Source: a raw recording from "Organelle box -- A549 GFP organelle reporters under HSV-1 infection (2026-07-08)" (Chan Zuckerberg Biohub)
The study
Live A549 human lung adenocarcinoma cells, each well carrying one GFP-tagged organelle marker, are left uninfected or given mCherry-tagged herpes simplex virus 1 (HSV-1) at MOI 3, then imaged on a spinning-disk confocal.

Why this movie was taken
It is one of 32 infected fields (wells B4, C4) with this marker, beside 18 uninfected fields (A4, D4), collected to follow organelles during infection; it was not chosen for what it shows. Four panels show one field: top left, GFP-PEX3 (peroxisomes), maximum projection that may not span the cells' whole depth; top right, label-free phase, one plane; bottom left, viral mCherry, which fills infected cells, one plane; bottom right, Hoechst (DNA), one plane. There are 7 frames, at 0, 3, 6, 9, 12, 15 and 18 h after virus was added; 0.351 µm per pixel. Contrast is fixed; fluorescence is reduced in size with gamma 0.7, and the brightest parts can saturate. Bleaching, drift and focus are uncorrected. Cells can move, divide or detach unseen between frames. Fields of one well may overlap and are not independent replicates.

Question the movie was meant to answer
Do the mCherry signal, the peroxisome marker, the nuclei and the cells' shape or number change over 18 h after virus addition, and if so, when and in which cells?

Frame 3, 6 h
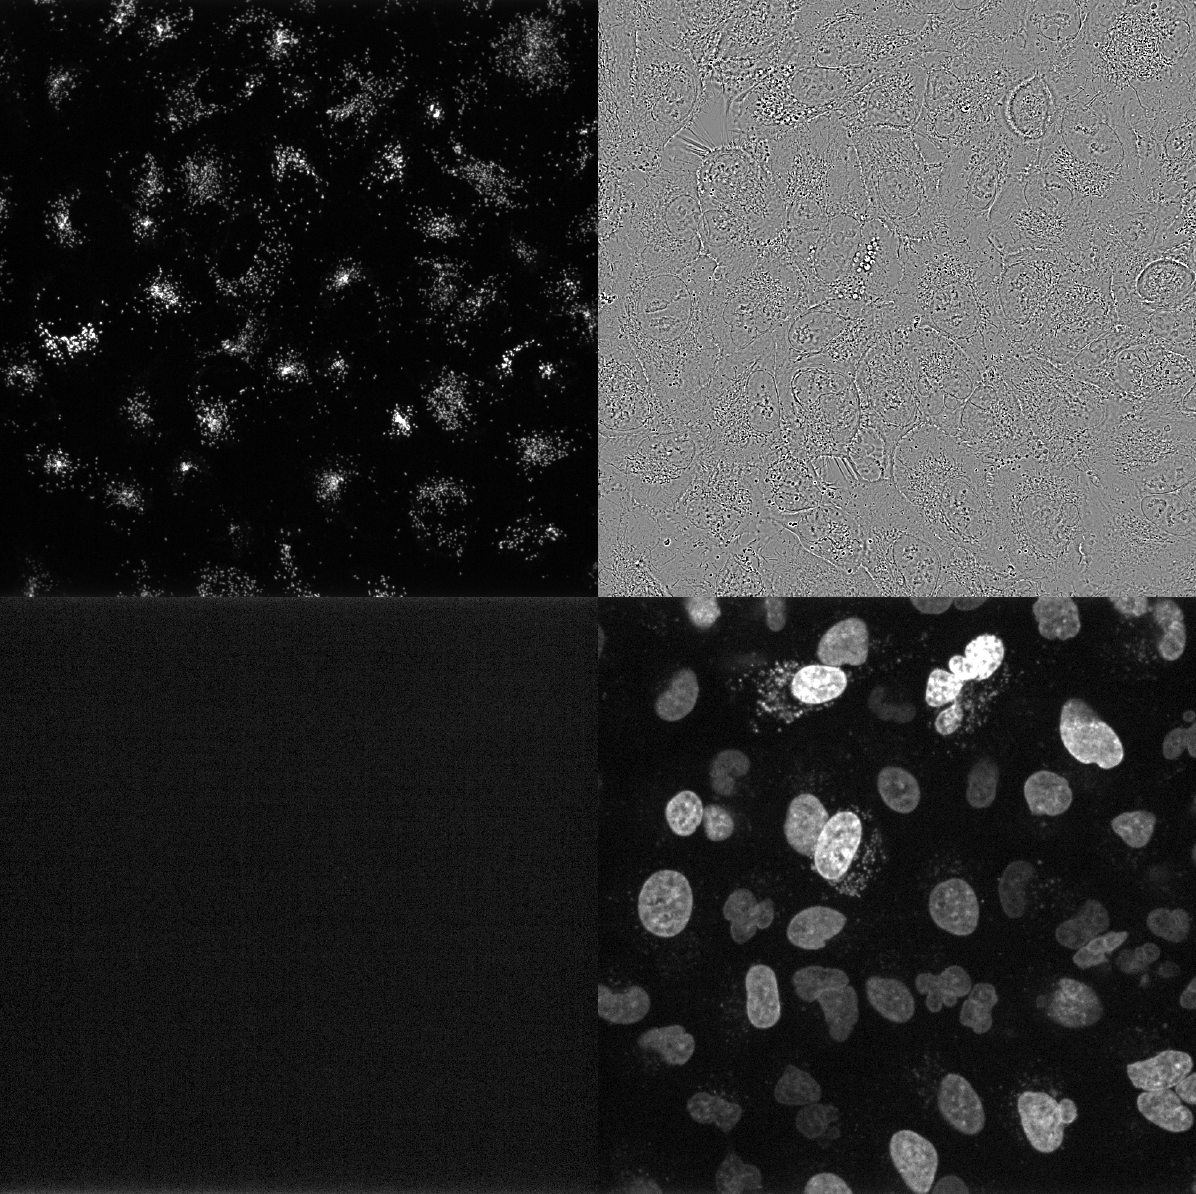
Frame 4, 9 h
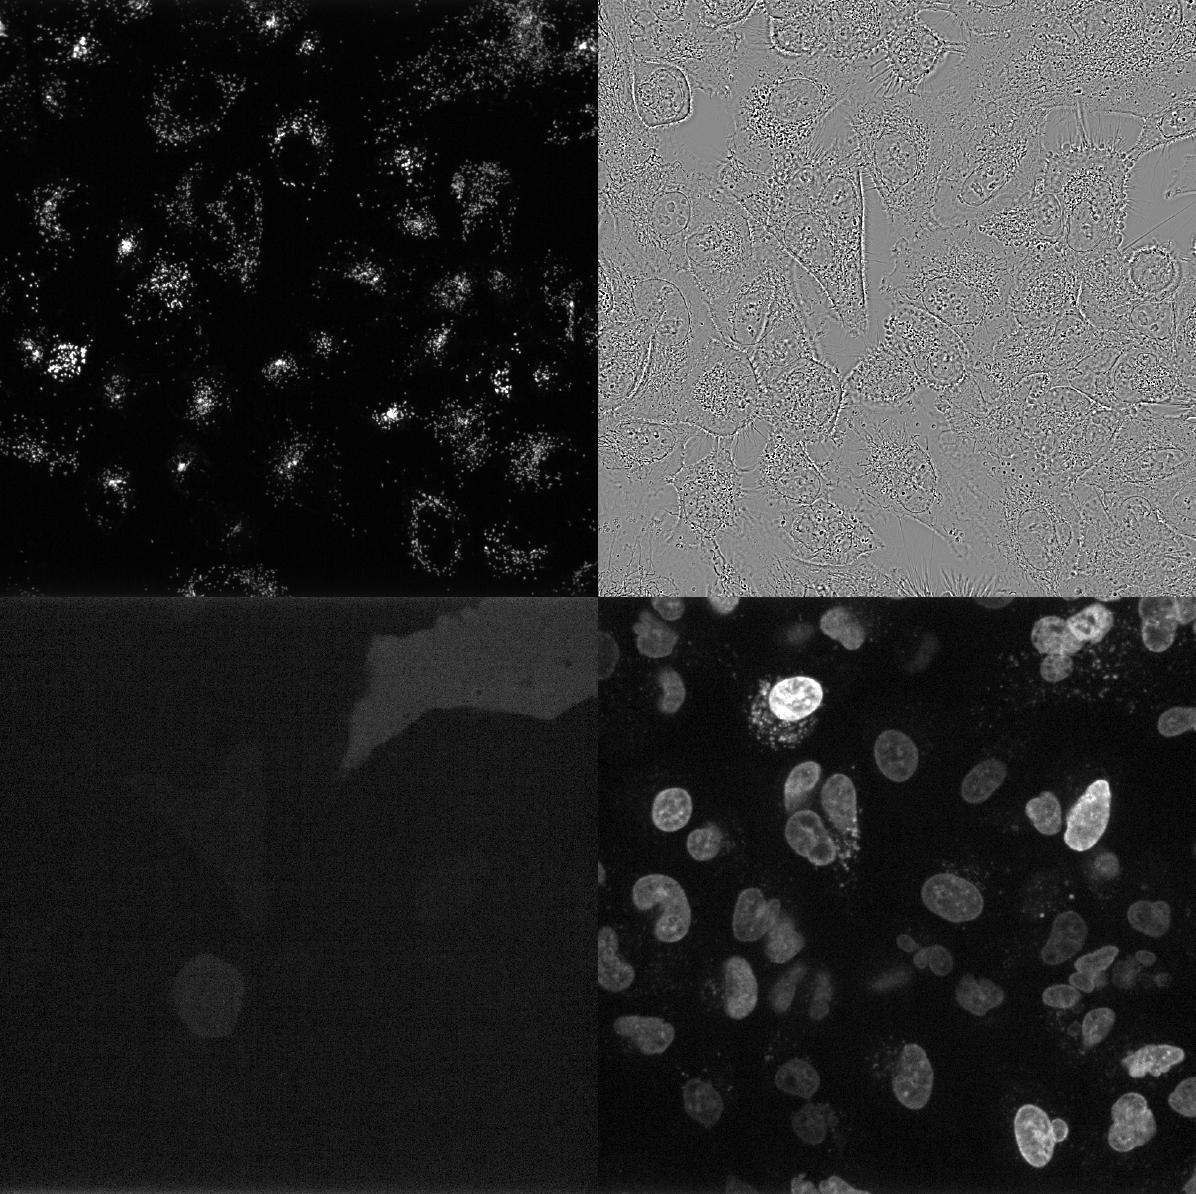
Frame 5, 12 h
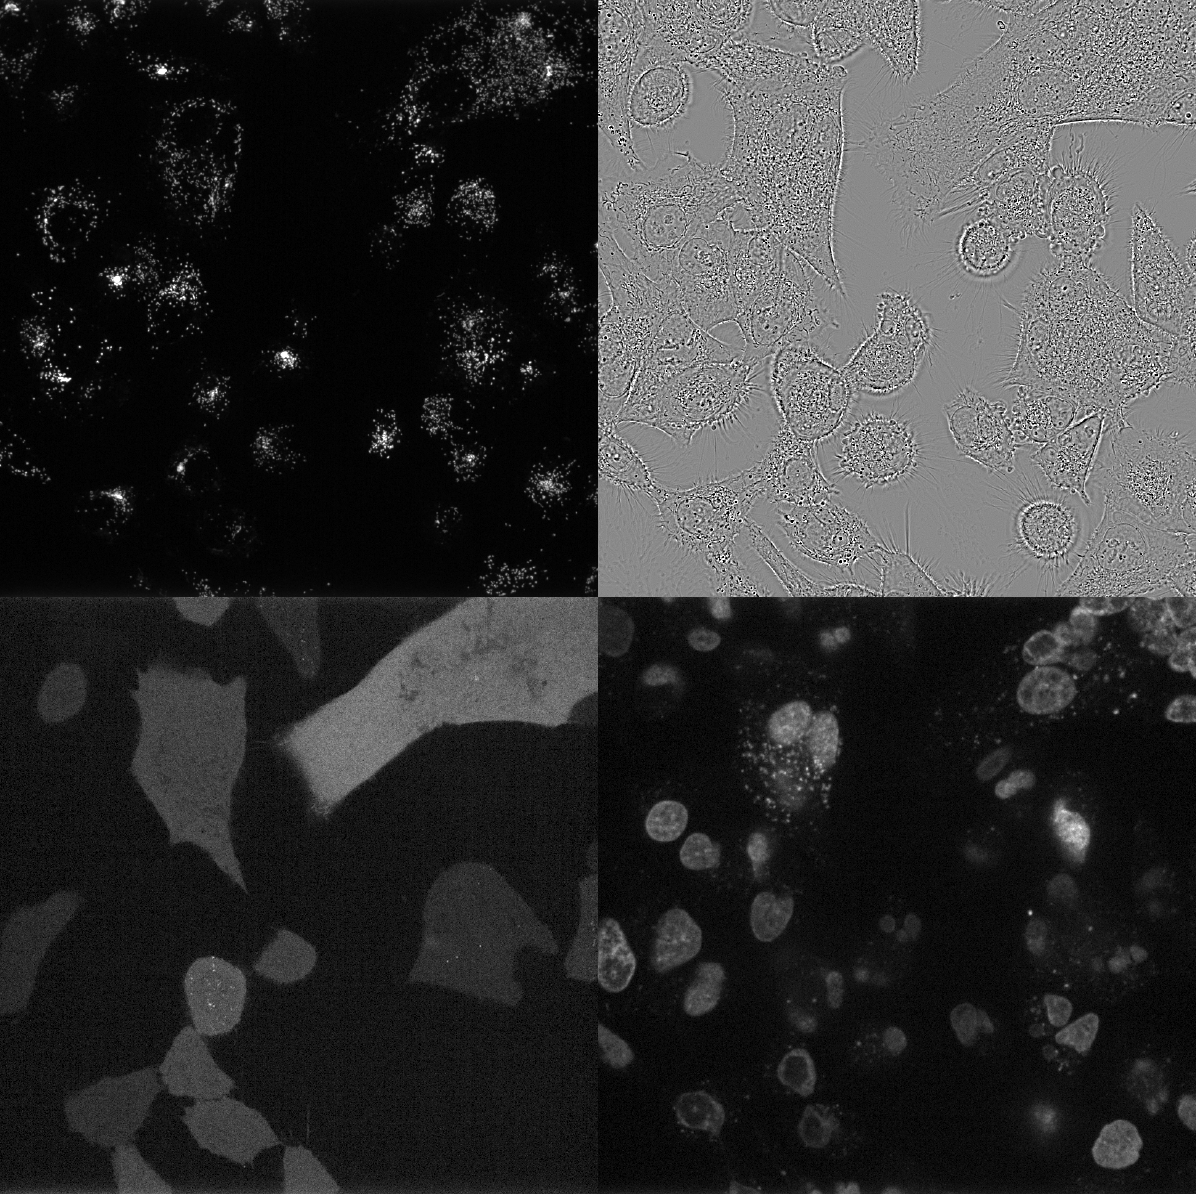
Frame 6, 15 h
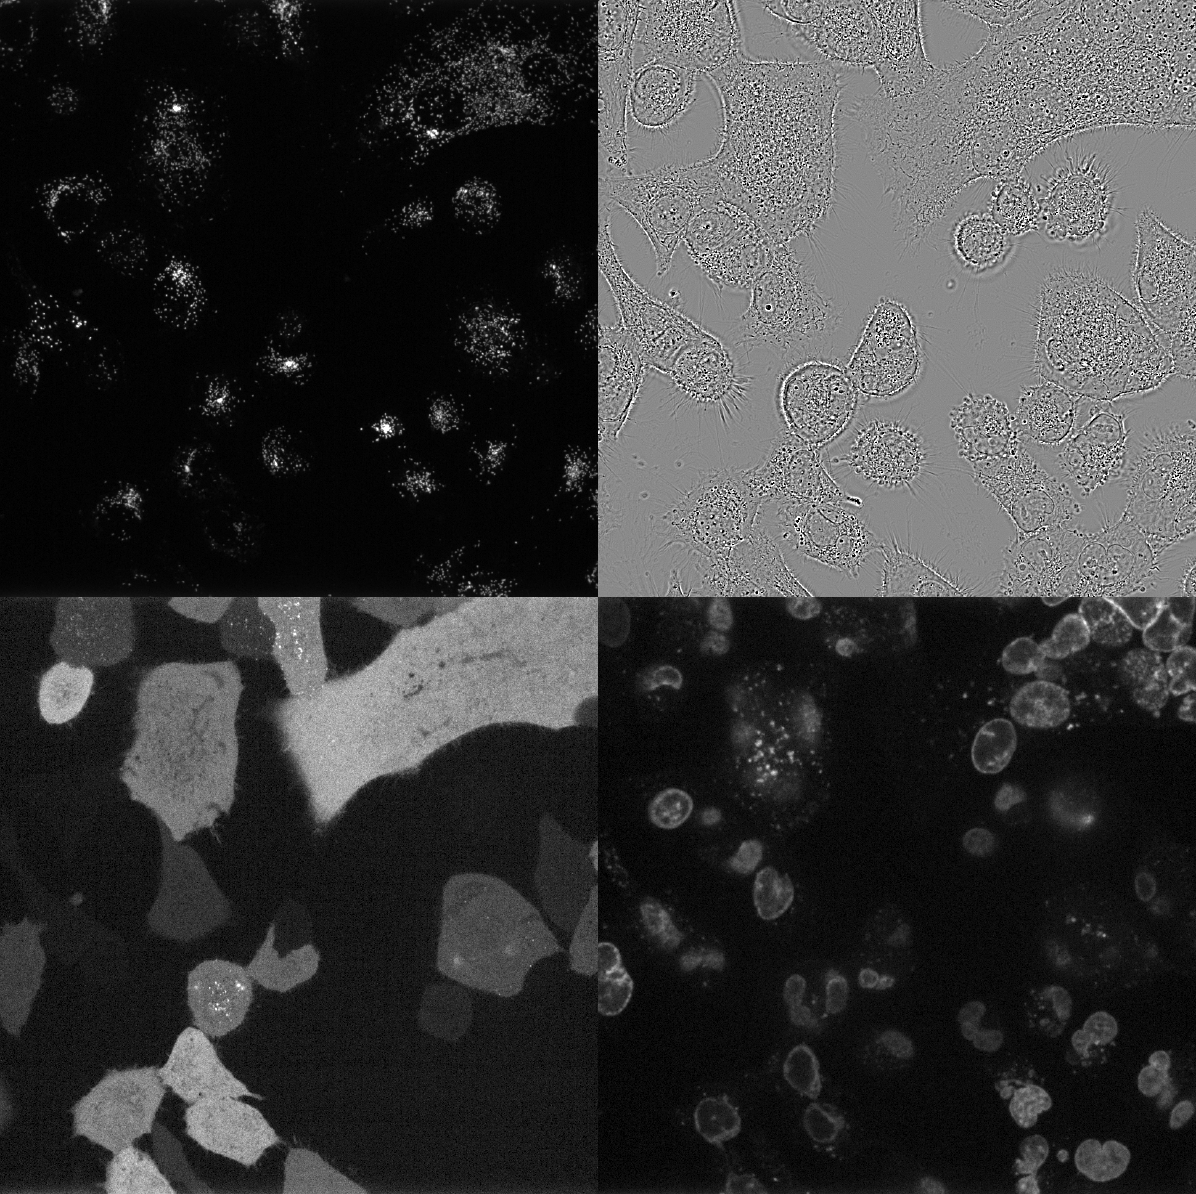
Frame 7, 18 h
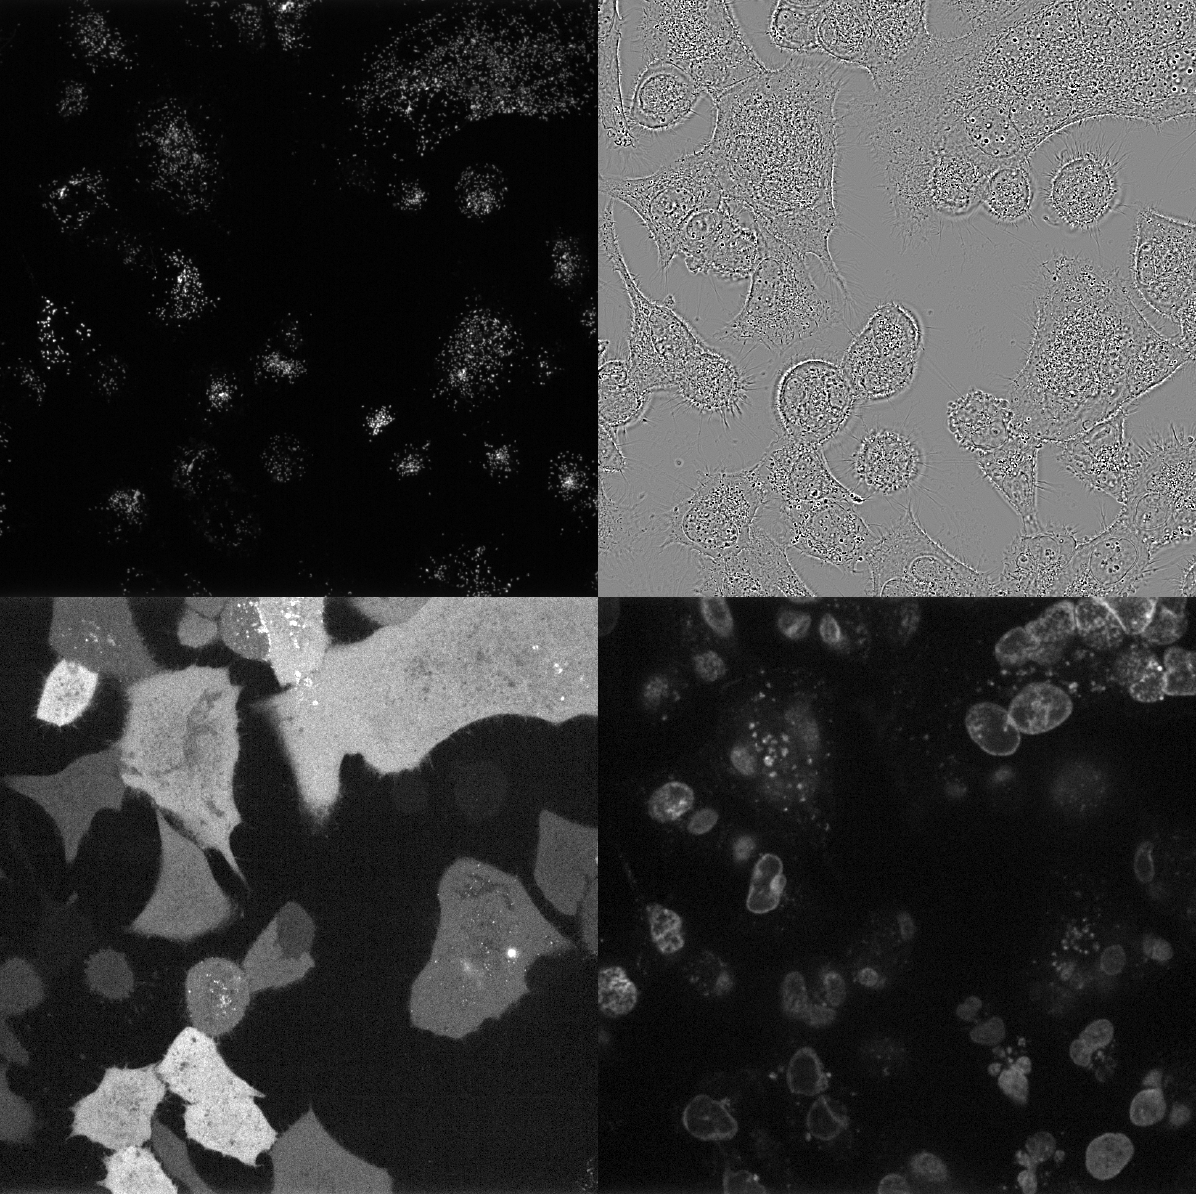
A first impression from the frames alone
The earliest infected cell appears to take in neighbours selectively. Seen: a broad cell with several clustered nuclei shows mCherry first. An mCherry-negative cell with an oval nucleus and compact peroxisome cluster lies at its edge at 12 h. That cell's outline is gone by 15 h, and a nucleus and a peroxisome focus lie inside one continuous mCherry outline. Known: HSV-1 glycoproteins can fuse cells, but many strains make few syncytia. Inference: fusion is restricted to a few broad cells, while adjacent compact positive cells keep separate outlines and unequal mCherry. The unusual point is this selectivity. Overlap or detachment could look the same, and lobed or clustered nuclei were present before infection was visible.

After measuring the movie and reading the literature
Herpes-infected lung cells fuse with a neighbour
In herpes-infected lung cells a broad many-nucleus cell probably fuses with an unlabelled neighbour between 12 and 15 hours, and three similar mergers between 6 and 9 hours in two other infected fields, involving ordinary-sized cells, point to ordinary cell fusion during infection rather than a special ability of broad cells.

The tests that would prove fusion could not be run: no membrane label, Z-stack, short interval, two-colour mixing or fusion-defective virus. One test came out against the tracking: integrated Hoechst in the neighbour's nucleus went from 52 at 12 h to 242 at 15 h in one plane. Its identity across that gap is therefore an inference.

What is seen supports the first reader's event. At 9 h a broad cell with clustered nuclei is the brightest mCherry-positive cell, though fainter ones exist. A neighbour with an oval nucleus and compact peroxisomes is at mCherry background. At 12 h it is still separate in phase, and mCherry falls from about 117 to 25 grey across its nucleus. At 15 h its outline is gone, and a nucleus and compact peroxisome focus lie within the broad cell's mCherry. The nucleus is filled to 0.89-0.91 of the cytoplasm; resident nuclei read 0.92-0.95, and six of seven eye-picked readings at overlapping or abutting cells 0.11-0.47. An automated version of this comparison missed the known dark patches and is not counted. The focus's signal varied, and GFP is a projection, so it is weak support.

Fusion recurs. In 3 of 4 infected fields I found four mergers by eye: this one, two in B4_10 and one in B4_8, plus a candidate in C4_15. In well B4, cells with visible borders or gaps at 6 h share one outline at 9 h, with near-uniform mCherry. The search was not blinded. Two uninfected fields cannot be scored by mCherry, and an automated nuclear-cluster count did not separate them from infected fields. So the link to infection rests on timing and known biology, not on a matched control.

Selectivity is weaker. Rounded cells at the same edge stay near background, and touching positive cells keep boundaries at 18 h. But the two B4_10 pairs were ordinary-sized before merging, so fusion is not restricted to broad cells; breadth may partly result from it. Contacts were not counted, so no rate or preference is claimed.

The record names no strain and has no paper. The nearest paper opened, PMC5962101, reports drug-induced HSV-1 syncytia in Vero cells and says fusion is otherwise rare; strains differ. A fusogenic strain or variant is a plausible, untested cause. What is left as new is a live description in A549 cells of a known process.

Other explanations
1. The neighbour detached or moved and the 15 h nucleus came from within the expresser (about 10%). For: 3 h gap; Hoechst signal up 4.7-fold and area up 2.8-fold from 12 to 15 h. Against: nearby position, a compact peroxisome focus appearing in the same interval, no nucleus at that spot in the 12 h plane; change of plane or nuclear flattening could also raise both values.
2. Overlap without fusion (about 3%). Against: the nucleus is filled with mCherry at 0.89-0.91, whereas six of seven eye-picked readings at overlapping or abutting cells were 0.11-0.47; the seventh (0.98) was outside the dark patch. For: one mCherry plane, no membrane label.
3. The neighbour's own expression with a hidden boundary (about 2%). Against: jump about 2.5 times the largest measured onset; no dip. The onset measure is untracked.
4. Pre-existing multinucleate cells: explains some clusters (one B4_8 partner already had two nuclei at 6 h; clusters occur in controls) but not loss of borders between 6 and 9 h.
5. Coincidentally equal expression in abutting cells at 6-9 h: possible for one pair, less likely for three groups; two B4_10 pairs stay close to equal at 12 h.

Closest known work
Nearest opened: PMC5962101 (passages read). HSV-1 KOS and 17 form syncytia in Vero cells with salubrinal; it says fusion is rare in HSV-1 infection and names syncytial mutations in gB, gK, UL20 and UL24. Same: HSV-1 cell fusion. Differs: drug-induced, fixed cells scored at 12-18 h. Left as new here: live before-and-after frames in A549 cells with peroxisomes and chromatin, which is descriptive.
PMC10675736 (passages read): strain HB94 fuses strongly, HN19 only a little; fixed Vero cells, MOI 0.01, 24 h.
PMC13556964 (passages read): review of syncytium-forming HSV-1 and its mutations.
PMC12499918 (abstract opening only): evolution to syncytial plaques in Vero culture.
PMC10892784 (abstract opening only): ANG gB enhances cell-cell fusion.
PMC7948757 and PMC9262197 (word searches): no HSV-1 syncytium passage found.

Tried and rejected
Unbiased nucleus-to-ring mCherry ratios: the event nucleus read 0.95 and 0.92 within the 0.8-1.1 bulk, but the screen found no nucleus below 0.6 in any field, so it missed the dark patches visible by eye and is not used as evidence; the eye-picked comparison in a check is all that remains. Two of those seven readings are one B4_10 cell in successive frames and one is an abutting cell, so they are not seven independent overlaps. Hoechst identity test: came out against constant signal. mCherry-region segmentation: split single cells and joined touching ones. Nuclear-cluster count: largest clusters 2-4 in controls, 1-6 in infected fields over all frames, no clean separation. C4_15 mass balance: areas not comparable; the partner's nucleus was not in plane at 9 h, so it stays a candidate. B4_10 15-18 h candidate: faint internal boundary, not counted. RAW DATA: GFP is a maximum projection, so the peroxisome focus could lie above or below; Hoechst and mCherry are single planes, not projected or averaged over time. Size reduction could hide a thin border, and 3 h sampling could join two different nuclei into one track. Neither easily explains an mCherry-filled nucleus.

